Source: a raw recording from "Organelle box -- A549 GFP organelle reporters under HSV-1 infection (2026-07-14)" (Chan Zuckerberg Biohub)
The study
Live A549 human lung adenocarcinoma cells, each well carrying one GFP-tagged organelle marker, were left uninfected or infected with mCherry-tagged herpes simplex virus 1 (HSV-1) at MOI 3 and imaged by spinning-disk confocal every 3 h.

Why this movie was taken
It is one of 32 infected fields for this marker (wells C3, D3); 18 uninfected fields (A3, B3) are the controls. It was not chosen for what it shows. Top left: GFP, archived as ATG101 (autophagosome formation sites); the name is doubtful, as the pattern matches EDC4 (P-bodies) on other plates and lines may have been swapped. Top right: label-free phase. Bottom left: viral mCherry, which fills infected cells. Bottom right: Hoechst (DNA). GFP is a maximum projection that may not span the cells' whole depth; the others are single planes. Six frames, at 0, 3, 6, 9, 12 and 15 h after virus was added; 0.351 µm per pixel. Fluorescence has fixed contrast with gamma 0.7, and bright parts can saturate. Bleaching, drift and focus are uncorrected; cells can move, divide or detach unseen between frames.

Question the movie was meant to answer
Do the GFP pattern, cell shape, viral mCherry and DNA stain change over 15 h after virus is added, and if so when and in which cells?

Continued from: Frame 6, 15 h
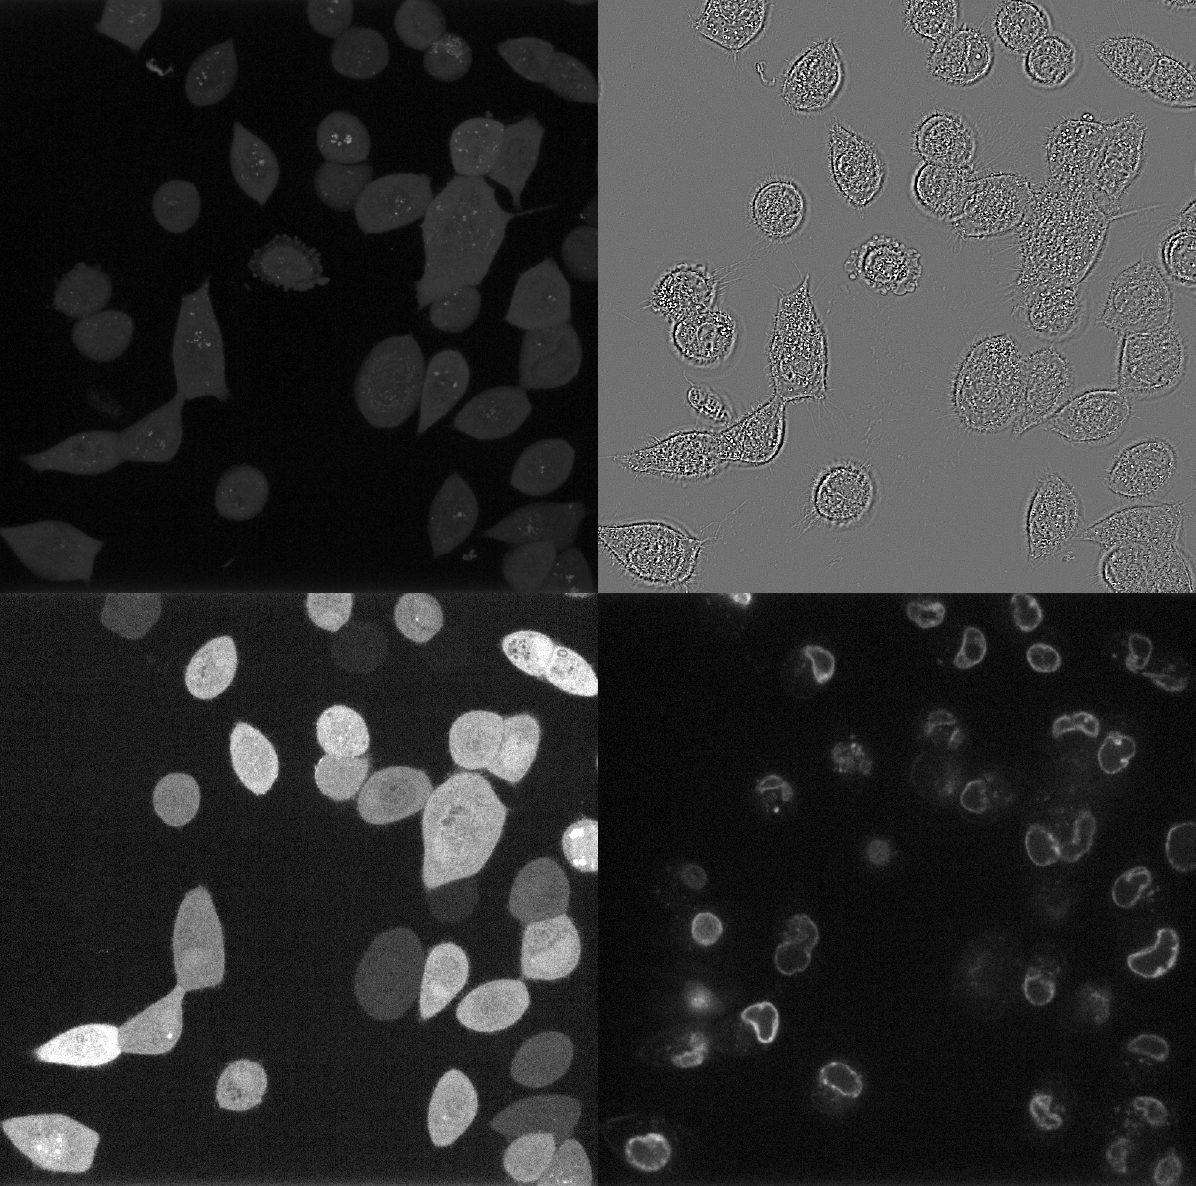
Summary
HSV-1 progressively takes over these A549 cells, but neighbours run on different schedules. At 0 h most cells are spread, with textured interphase nuclei, many GFP foci and no detectable mCherry. By 3 h many have rounded and left retraction fibres as adhesion fails, while mCherry is only just detectable in two or three. Nine cells are clearly positive at 6 h, about 25 at 9 h, 30 at 12 h and 32 of some 36 at 15 h, when late starters still brighten. Cell cover falls from about 53% to 30% of the field, while three uninfected fields fill in from about 50–60% to 86–96% and contain dividing cells. No mitotic figure appears here in six frames.

As expression spreads, DNA moves into rims around dark centres, seen first in one cell at 3 h and widely from 9 h. In other work, HSV-1 replication compartments displace host chromatin this way (PMC6832731), so they are the likely cause here. GFP foci pass through meshes or streaks in many cells before appearing as fewer, larger clusters. Diffuse GFP falls by almost half but stays nearly steady in uninfected fields, so bleaching alone is unlikely; virus-induced loss of host synthesis is plausible but untested. Rounding is partly reversible, and positive cells keep their mCherry, so widespread lysis is not evident by 15 h.

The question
All four readouts change. Shape changes first, by 3 h, in many mCherry-negative cells. mCherry is clear from 6 h, reaches most cells by 9–12 h and is still rising at 15 h. DNA rims are isolated at 3 h and common at 9–15 h, mainly in positive cells. GFP streaks and meshes run from 6 to 15 h, cell by cell around or after reporter onset, and clusters follow. The central blebbed cell and left pair never turn positive. In the uninfected fields checked, cells spread, nuclei are not rimmed and no comparable mesh was seen, so sustained rounding, DNA rims, GFP dimming and meshes go with infection. Early foci loss and Hoechst dimming also occur without virus. Whether the inoculum itself triggers the first rounding, and what the GFP protein is, stay unresolved.

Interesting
1. Rounding precedes detectable reporter and can reverse: the elongated cell re-spreads by 6 h and the giant cell by 15 h. In fibroblasts, rounding usually accompanies late gene expression (PMC7948757). Early viral signalling or an inoculum component could trigger it here, or the reporter may simply lag. The sequence is clear, the cause is not. Compare mock inoculum and UV-inactivated virus at 10-min intervals, with actin and adhesion markers.

2. A transient GFP meshwork appears around mCherry onset, in one cell at 6 h and in the giant cell and one near the top at 15 h, and it recurs in two other infected fields. The marker may briefly move to membrane or cytoskeleton. The timing is fairly secure, the structure unknown. Verify the line by sequencing, then image z-stacks with ER, microtubule and ICP4 markers.

3. The broad cell seems to absorb a small neighbour between 6 and 9 h and then holds two nuclei in one evenly labelled cytoplasm. Virus-driven fusion is likely, overlap is not excluded. A membrane dye and z-stacks would decide.

4. Three cells remain mCherry-negative, and the central blebbed cell, already blebbed at 0 h, keeps a compact, unrimmed nucleus. They may have escaped infection, as random delivery at MOI 3 predicts for about 5% of cells, or have blocked it or been already damaged. Their negativity is fairly sure, the reason is not. Stain for ICP4, viral DNA, interferon-induced proteins and viability.

